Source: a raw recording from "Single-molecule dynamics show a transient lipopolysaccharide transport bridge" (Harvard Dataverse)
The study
The authors label one subunit at a time (LptA, B, C, D or E) of the machine that carries LPS from the inner to the outer membrane of bacteria (inferred to be live Escherichia coli), and film single molecules by TIRF microscopy, which lights only the side of each cell next to the coverslip. Fast recordings serve tracking; slower ones serve spot lifetimes.

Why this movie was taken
It is one of several lifetime recordings of LptC, the inner-membrane-anchored subunit, in untreated cells. Grey shows labelled LptC; tag and exact dye are unknown. Cell outlines are not shown. No stimulus is recorded. 150 frames, 0.50 s apart (exposure unknown), cover 0 to 74.8 s, the start of a 200 s recording. The view is a spot-rich 30.7 µm crop of an 82 µm field, 0.080 µm per pixel after 2x enlargement, lightly smoothed, with a static background subtracted and fixed contrast; the brightest objects saturate. Bleaching and drift are uncorrected. Spots may also vanish by blinking or leaving the lit zone, and some may be dye stuck to the glass.

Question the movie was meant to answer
How long do individual LptC spots stay visible at one place, and how do they behave over time?

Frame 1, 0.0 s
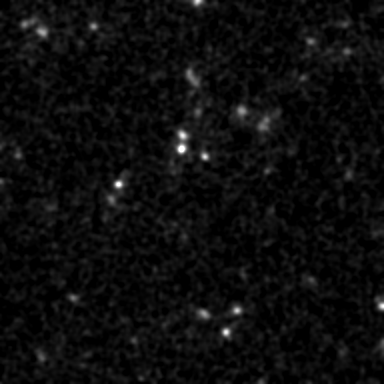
LptC sits in the inner membrane of what are presumably live E. coli, anchored by a single helix with its main domain in the periplasm. From other work, the ATPase LptB2FG extracts LPS from the inner membrane and pushes it through LptC onto a periplasmic bridge of LptA, which docks on LptD/E in the outer membrane. An LptC built into a complete bridge should be nearly immobile, because outer-membrane proteins barely diffuse, whereas LptC that is free or held only by LptB2FG should wander in the more fluid inner membrane. Slow filming favours the first kind: a confined molecule piles its light into one spot, while a mobile one smears out. How long spots persist therefore bears on how long bridges last, with bleaching setting an upper limit.

At the start, labelled LptC is sparse. Roughly a dozen compact spots, including a close pair near the centre and a trio lower down, look like molecules held still during the exposure, though dye on the glass would look the same. Fainter, blurred patches and one elongated streak above the pair are probably moving or overlapping molecules. The neighbouring spots may share a cell, but no outlines confirm it. One frame cannot yet show binding, or whether the brightest spots hold several molecules.

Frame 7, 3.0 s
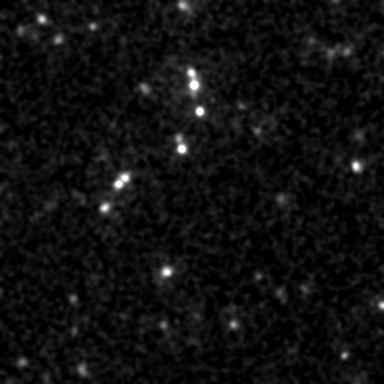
LptC is splitting into molecules that stay put and molecules that pause briefly, then move on or go dark. The lower member of the central pair, the bright spot down and to its left, and one at the right edge hold their places throughout, as expected for LptC tied into a bridge, though glass-stuck dye would do the same. The trio counted earlier as held still was mostly transient: one member is gone by 0.5 s, another by 1.5 s, and the third fades around 2 s. Too brief to equate with bridge loss, these could be pauses, blinking or bleaching.

Just above the pair, a blurred patch sharpens by 1.5 s into a spot that then stays fixed, probably a wandering LptC being captured. The streak higher up fades, returns at 2.5 s and resolves into two spots. The lower-left spot broadens, then shows a distinct neighbour about 0.75 µm away, suggesting a mobile molecule passing or settling beside a fixed one. New arrivals roughly offset losses, so bleaching is not yet dominant.

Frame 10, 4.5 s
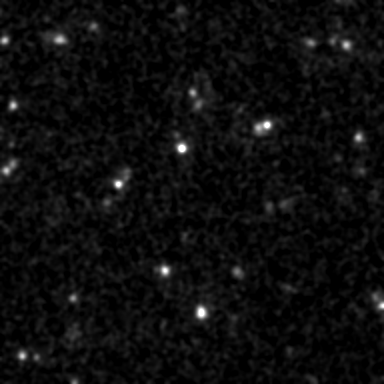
LptC exchanges quickly between held and mobile states around a few molecules that do not let go. The lower central spot, the lower-left spot and the right-edge spot have now stayed put for 4.5 s, so bridge-bound LptC remains plausible, but so does dye on the glass.

The LptC captured above the central pair has let go: it stretches sideways at 3.5 s, leaves only a faint smear at 4.0 s, then gives way to a dim signal about 0.6 µm away. That sequence looks more like release after roughly 2 s than simple bleaching, although a neighbour that moved off at 4.5 s could also supply the dim signal. That neighbour is the inner of the two spots higher up. The outer one is lost at 3.5 s; the inner one keeps its site until 4.0 s and is replaced at 4.5 s by a weaker signal about 0.65 µm along. The lower-left spot's neighbour blurs, probably loosening rather than settling.

Two new sites, right of centre and below it, light up at 3.5 s and hold through 4.5 s, the first as two LptC about 0.75 µm apart from 4.0 s. These may be fresh captures, perhaps of LptC by partners such as LptB2FG or LptA, though recovery from a dark state would look similar.

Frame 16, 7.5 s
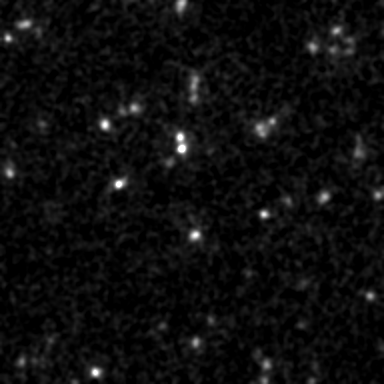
LptC keeps wandering within small territories, while only two of the molecules bright at the start have kept their places throughout. The lower central and lower-left spots hold position for the full 7.5 s. Their steadiness rules out stage drift as the cause of the movement nearby, but they could still be either bridge-bound or stuck to the glass. The right-edge spot no longer belongs with them: it leaves its place abruptly by 5.5 s, and by 7.5 s only a spot about 1 µm away remains.

Beside the lower central spot, LptC sharpens at 5.5 s, smears sideways by 6.5 s and is compact again by 7.0 s. This fits one molecule pausing repeatedly within a cell, or successive visitors, better than a single release. Above, LptC alternates between spots and a streak about 2.5 µm long, probably movement along one cell. The two recent capture sites fare differently. Right of centre, one member of the pair wanders and spreads into an irregular cluster, while light persists at the other member's site, as if a dimmer LptC has stayed there since 4.0 s. Below, LptC shifts about 0.75 µm at 6.0 s, then fades.

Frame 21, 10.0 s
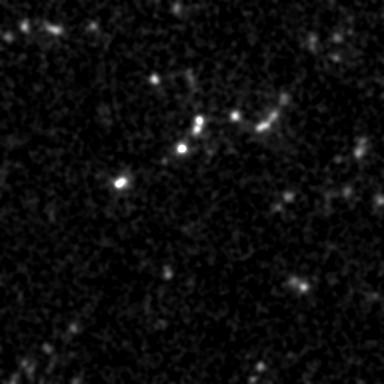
LptC continues its brief holds and fast relocations around the same two anchored molecules. The lower central and lower-left spots have now held for 10 s, and the lower-left one brightens and lengthens at 10.0 s, probably because a second LptC overlaps it.

Above the lower central spot, LptC fades at 8.0 s, is bright and compact at 9.0 s, dims at 9.5 s, and reappears as two touching spots about 1 µm farther out. On its opposite side, LptC sharpens at 8.5 s, vanishes, and returns at 9.5 s. Both sides being occupied at 8.5 s suggests more than one mobile molecule there.

New holds are short: a spot toward the upper right stays bright for about 1 s, then nearly disappears, while one right of centre, sharp from 9.0 s, is still in place. Next to it, a cluster draws into a curved chain about 3 µm long, plausibly LptC along one cell. Below centre, a bright spot fades to a trace between 8.0 and 8.5 s; bleaching, blinking and release are all possible.

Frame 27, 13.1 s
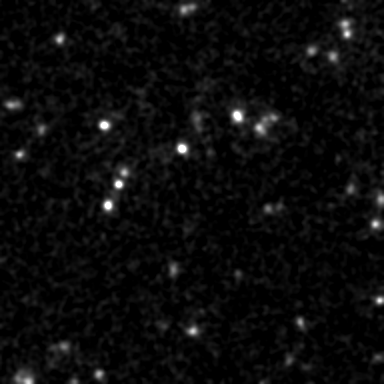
The two anchored LptC molecules have now held for 13 s, while mobile LptC keeps visiting the membrane around them. The lower-left molecule is round again by 10.5 s, supporting the idea that a second LptC had only overlapped it. A neighbour appears beside it at 12.6 s, and by 13.1 s three spots lie along a line about 3 µm long, plausibly one cell with mobile LptC on either side of an anchored one.

The touching pair above the lower central spot holds for about 1 s, smears at 11.5 s, resolves again, then largely disappears by 12.6 s. Farther out, LptC goes from a streak to a bright spot by 11.5 s and is gone by 12.6 s: a hold of roughly a second, ended by release, blinking or bleaching. Right of centre, LptC dims and spreads sideways, then is bright and compact again at nearly the same site by 12.6 s, so either the original molecule stopped again or another took its place.

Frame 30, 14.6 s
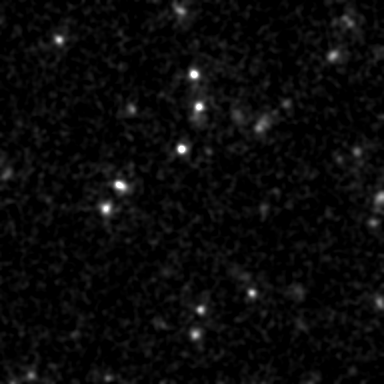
LptC stops moving at two sites along what is probably one cell. Above the lower central anchored molecule, a faint haze at 13.1–13.6 s becomes a row of weak patches at 14.1 s, then two sharp, bright spots about 2.6 µm apart at 14.6 s. They lie where LptC streaked earlier, so mobile molecules were probably captured or paused there within about half a second. Haze beside the nearer spot suggests some LptC is still moving. One frame cannot tell bridge assembly from a pause.

Holds also end. The bright LptC right of centre dims at 14.1 s and leaves only a blur at 14.6 s, after about 2 s at that site, which favours release over bleaching. Another, left of centre, weakens and is gone by 14.6 s with no blur at its site, so bleaching or blinking is as likely.

Both anchored molecules reach 14.6 s. The lower-left one absorbs its upper neighbour's light by 13.6 s, then elongates across the earlier line, again probably from an overlapping mobile LptC.

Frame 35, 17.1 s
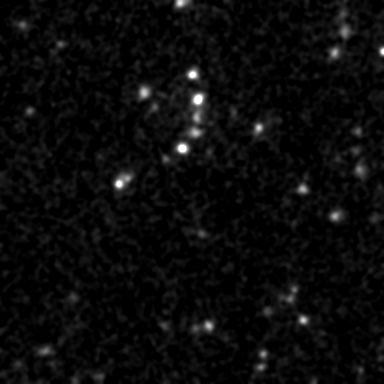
Of the two LptC holds that formed on the same probable cell, only the outer has lasted. Above the lower central anchored molecule, the outer LptC stays at one site from 14.6 to 17.1 s, the better bridge candidate, though 2.5 s is still within reach of a long pause. The inner one blurs at 15.1 s, and a hold appears about 0.5 µm closer to the outer spot by 15.6 s. That hold broadens and brightens at 16.1 s as a nearby spot disappears, probably because a mobile LptC has joined it. Patches between it and the anchored molecule suggest others still wander there.

Beside the lower-left anchored molecule, one neighbour blurs and vanishes by 15.6 s as another appears on the opposite side and lingers: the same LptC moving past, or an exchange. Right of centre, a bright signal appears at 15.6 to 16.1 s about 0.25 µm from the dimmer LptC that has been there since 4.0 s, then the light at that site falls back toward its earlier level by 17.1 s. A second molecule probably paused beside the first and left, so the dimming need not mean that the long-held LptC is being lost. Both anchored molecules reach 17.1 s.

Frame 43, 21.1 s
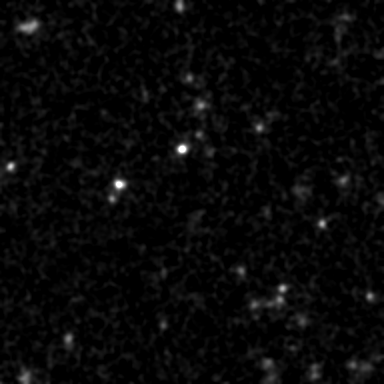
The outer LptC lets go first: it dims and blurs by 17.6 s, leaving a weaker signal about 0.35 µm away that lingers to 21.1 s, so the longer pause of the pair is now the inner one's. The inner LptC stays compact from about 15.6 to 20.1 s, then is gone by 20.6 s. Only a dim signal about 0.5 µm away appears at 21.1 s, so bleaching and release both remain possible. Right of centre, the dimmer LptC has kept its site for about 17 s since 4.0 s, at nearly constant brightness once its bright visitor had left, making it the stronger candidate for a bridge. Another captured farther right by 18.6 s is still held.

Between the two anchored molecules, LptC stops at one site at 19.1–19.6 s and is gone by 20.1 s, as are two holds below centre that lasted at least 1 s. Around the lower-left molecule, LptC flanks both sides at 18.6–19.1 s, implying at least two mobile molecules rather than one passing back and forth. Both anchored molecules reach 21.1 s. Two survivors are too few to say how much of the loss elsewhere is exchange and how much is bleaching.

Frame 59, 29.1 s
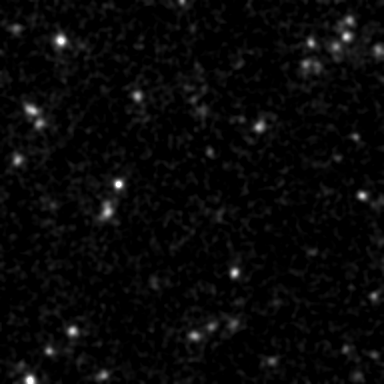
One of the two LptC molecules fixed since the start is lost. The lower central spot stays bright and in place through 26.6 s, and its site is empty at 27.1 s, with nothing displaced beside it except a neighbour that was already there. A dimmer spot about 0.9 µm away appears only at 27.6 s and moves on, so it is more likely another mobile LptC than the lost one. A complete loss within one frame fits bleaching or a dark state of one or very few dyes better than release, although a released molecule could have smeared out of sight. It cannot separate bridge-bound LptC from dye on the glass.

The lower-left anchored molecule persists, while LptC beside it merges with its light at 26.6 s, separates by 27.6 s and blurs again. Right of centre, LptC has kept its site for about 25 s since 4.0 s as others came and went nearby, which strengthens it as a bridge candidate. The molecule captured farther right shifts by 25.1 s and is then lost. Three new stationary signals start between 26.6 and 27.6 s, at the upper right, on the right side and at the lower left, and all remain at 29.1 s. Several LptC spots also cluster at the upper right, so the visible mobile pool is not yet depleted by bleaching.

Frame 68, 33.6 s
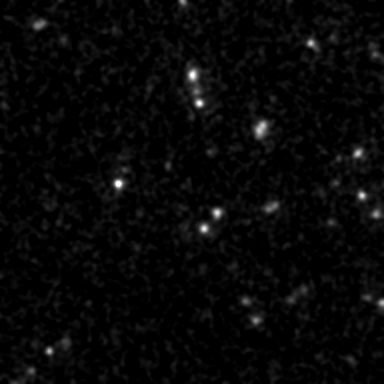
A mobile LptC near the top becomes fixed. Signals there at 30.1–30.6 s and 32.1 s lie 0.2 to 0.35 µm from one another's or the later site, but from 32.6 s an LptC sits at one place, steady to a few hundredths of a micron, while a second LptC shifts beside it. This looks like capture of a wandering molecule, the kind of event that docking onto a bridge would produce, though a second or so cannot show that.

The lower-left anchored molecule reaches 33.6 s. Its neighbour compacts at 30.1 s, blurs by 32.1 s and is gone by 33.1 s, so whatever removed it left the anchored LptC untouched.

Right of centre, the dim LptC keeps its site until 32.1 s, about 28 s after it appeared. Three molecules line up there over about 2.6 µm at 30.1 and 31.1 s, plausibly in one cell. A bright signal then covers the site at 32.6 s, weaker light lies about 0.4 µm away at 33.1 s, and by 33.6 s the signal is elongated, probably two overlapping LptC. The long-held molecule has probably gone, whether by release or bleaching, and others have moved in.

Three other LptC sites, at the upper right, right side and lower left, stay occupied throughout. Two LptC appear near the centre between 33.1 and 33.6 s, so new holds still form, or dark dyes recover, despite bleaching.

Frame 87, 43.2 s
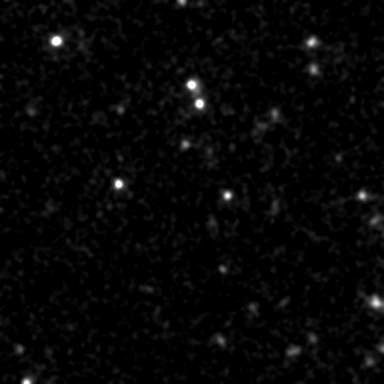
Long and short LptC holds coexist, and mobile molecules keep passing close to the held ones. The lower-left anchored LptC reaches 43.2 s. Neighbours lie on both sides of it at 36.1 s, on one side at 36.6 s and on the other from 38.2 to 40.2 s, so at least two mobile LptC share that stretch of membrane and no single one need have moved past. The LptC captured near the top at 32.6 s never leaves its site, now for over 10 s. Around it, LptC spreads into a chain of five spots about 4.7 µm long at 38.2 s, perhaps one long cell or two end to end, then thins to a single bright spot by 41.7 s.

Right of centre, the elongated signal resolves into two LptC about 2 µm apart by 35.1 s. The nearer one lies about 0.6 µm from the earlier long-held site, shifts back slightly and is gone by 39.2 s, so this is turnover of several molecules rather than one long hold. Near the centre, an LptC that stopped at 33.6 s goes nearly dark at 35.6–36.1 s and is back at the same place by 36.6 s, then lasts until 40.2 s. A return this exact suggests blinking, though quick recapture or replacement would look alike. A blur about 3 µm away sharpens by 43.2 s: probably a new capture, though relocation is possible.

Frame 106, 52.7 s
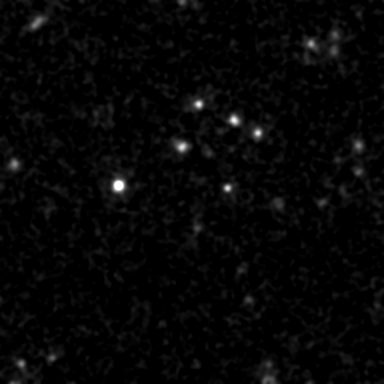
LptC still divides into a few long-held molecules and mobile ones that settle only briefly, and the companions often leave first. The lower-left anchored LptC reaches 52.7 s. Its light stretches toward a second LptC from 46.2 to 51.2 s and is round again at 52.7 s, so any companion stayed only seconds. Nearer the top, the inner member of a pair keeps its site for the full 9.5 s, while the outer signal shifts inward, then outward, returns and is gone by 52.7 s. Their different behaviour makes the inner LptC the better bridge candidate, though bound dye is not excluded.

The capture I reported near the centre at 43.2 s was short: that site is empty by 44.7 s. Another LptC is held about 0.6 µm away from 48.2 s onward. To its upper right, LptC alternates between blur and two compact spots about 2 µm apart, suggesting repeated pauses along one probable cell. The right-side site empties between 49.7 and 51.2 s; its neighbour was already visible, so bleaching is as plausible as release.

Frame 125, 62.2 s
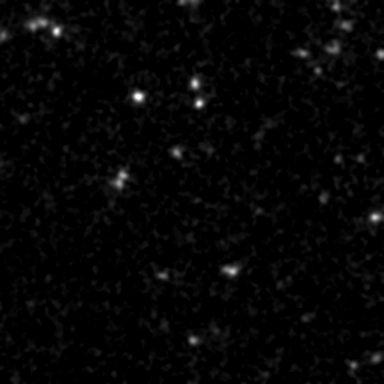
Both LptC molecules that were fixed from the start are now lost. The lower-left one is still bright at 53.2 s, dim and smeared at 53.7 s and absent from its site at 54.2 s. A dimmer signal lies about 1.2 µm away at 55.7 s, and LptC returns near the old site by 58.7 s but shifts by tenths of a micron from moment to moment, so these are probably mobile visitors. The loss after more than 53 s could be bleaching or release, and dye on the glass remains possible.

Nearer the top, the inner LptC never shifts as its outer companion comes and goes, and it has now held for about 30 s since 32.6 s, which makes it the best remaining bridge candidate. Two intermediate holds end, each after about 8.5 s. The LptC near the centre gives way to a faint blur about 0.5 µm away by 57.2 s, suggesting release. The outer of the two to its upper right, fixed from 52.2 s, stays put to about 61 s and leaves only haze by 62.2 s. Below centre, LptC held from 53.7 to 57.2 s becomes two weaker spots, then a blur, then one compact spot about 1.6 µm away at 61.7 s that is gone by 62.2 s. Movement along the same probable cell, with a new pause, fits this better than bleaching.

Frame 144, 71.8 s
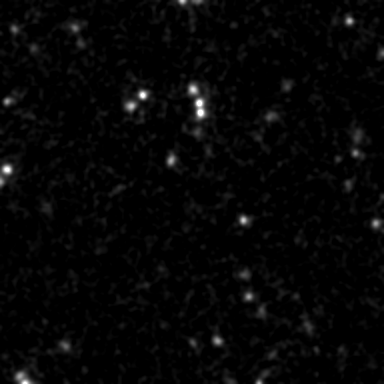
The inner LptC near the top still resists the traffic around it. Its site has been occupied without a break since 32.6 s, about 39 s, which strengthens it as a bridge candidate, though replacement or bound dye remains possible. Its outer companion is gone by 63.8 s. By 71.8 s two LptC flank the held molecule, about 0.7 and 1.2 µm away on opposite sides, so at least two others probably share that cell's membrane.

To its left, LptC behaves differently: its signal lies about 1.2 µm away by 63.8 s, is compact near the old site at 65.3 s and again from 67.3 to 68.3 s, is missing in between and at 68.8 s, then returns as a blur and finally two spots. Repeated pausing or exchange explains this better than one stable bridge. Below, two overlapping LptC dim, brighten strongly at 67.3 s as their light probably coincides again, become one compact spot, and are gone by 70.3 s, through release or bleaching. A bright LptC to the right of the inner one is compact at 63.8 s only and has dimmed half a second later, a pause of about one frame. New compact spots by 71.8 s show that holds still form or dark dyes recover.

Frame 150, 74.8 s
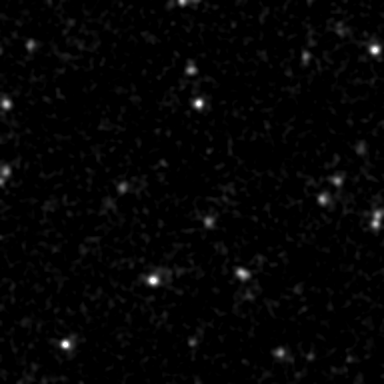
Mobile LptC comes and goes beside the held LptC near the top without dislodging it. The held molecule keeps its site throughout, about 42 s since 32.6 s. The companion about 0.7 µm to one side stays put until 72.8 s and its light merges with the held one's at 73.3 s, while a dimmer LptC brightens about 0.9 µm away on the other side at 73.8 s. This could be one LptC crossing along the cell. A simpler reading is two molecules, because an LptC already stood on that far side at 71.8 s and faint light is there again at 72.8–73.3 s, before the companion has left. By 74.3 s the held molecule is nearly alone. Independence from its neighbours strengthens the bridge case, but replacement or bound dye remains possible.

To its left, the two LptC blur in turn and are gone by 74.3 s. Below them, a blur sharpens into one bright LptC at 74.3 s and has dimmed by 74.8 s, so that hold was brief. Below centre, LptC dims at 72.8 s and a weak spot lies about 0.5 µm from its site at 73.3 s before disappearing, suggesting release. A bright LptC at lower left, compact from 74.3 s, shows that new holds still form or dark dyes recover.

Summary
LptC is anchored in the inner membrane. From other work, it forms a stable complex with LptB2FG [PMC6744409] and links it to the LptA bridge that carries LPS to LptD/E. LptC in a complete bridge should barely move, as TolA stops wandering when it is coupled to outer-membrane proteins [PMC5852019], while unbridged LptC should wander. The movie shows both behaviours, though not their molecular identity. Many LptC molecules blurred, sharpened for about 0.5 to 2 s and moved on or vanished. Added up over the movie, their positions trace rods about 2 to 5 µm long that are probably cells. A few holds lasted 8 to 10 s. Four sites inside these rods held LptC far longer: lower central (start to 26.6 s, empty at 27.1 s), lower-left (start to about 53.5 s), right of centre (4.0 to 32.1 s, with visitors overlapping at first), and one near the top (32.6 s to the end, unbroken). Their positions were steady to a few hundredths of a micron, so drift is negligible. Spots per frame fell by about a third over 75 s, so bleaching thinned but did not empty the visible pool; unlit or dark molecules may have replenished it.

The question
The movie answers partly. LptC spots persist from under a second to tens of seconds. Of roughly 120 holds of 2 s or more inside cells, about 11 reached 5 s and about five passed 10 s; the longest lasted about 28, at least 27, at least 42 and at least 53 s. The last three are minimum values, because two began before filming and one outlasted it. Between holds, LptC blurs, moves and stops again. Light displaced by about half a micron as a hold ends (57.2 and 73.3 s) suggests release, while the lower central molecule vanished within one frame with nothing displaced, which favours bleaching or a dark state. In two recordings of LptC with dark gaps, long holds survive at least as many exposures although each takes 2.5 times longer, and one site stays lit for 186 s. Bleaching therefore probably cuts many long holds short, though these were other days and the numbers are small. These are visible lifetimes, not bridge lifetimes. Dye on the glass is less likely for the four longest sites, since mobile LptC surrounds each of them, while isolated, dimmer fixed spots elsewhere have none around them. Dye beneath a cell, replacement and blinking remain possible. Two further long-lived signals, on the right side (27.6 to 50.7 s) and at the upper right (26.6 to 54.2 s), are harder to assign: the first has little traffic around it, and others crowd the second.

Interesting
First, LptC can be seen switching from wandering to fixed. Near the top, signals shift by tenths of a micron until 32.1 s, then one stays in place for at least 42 s. An earlier 4.5 s hold there (15.6 to 20.1 s) sat about 0.25 µm away, so this is not clearly the same docking site. Confidence is high for the change in mobility, low that it is bridge assembly. Two-colour imaging with LptD would test it.

Second, LptC keeps its site while neighbours come and go within a micron (36.1 to 40.2 s at the lower-left molecule, 71.3 to 74.3 s near the top). Bridges may leave the surrounding membrane passable. Confidence is moderate that neighbours move independently, but low that any truly crosses, because both sides were already occupied in each case. Faster two-colour tracking with cell outlines would decide.

Third, holds of a few seconds sometimes end in blur or displaced light, hinting at partial complexes that fall apart. Confidence is moderate for release, low for the cause. Compare LptA depletion and ATPase-dead LptB at several frame intervals, using fixed cells to measure bleaching.

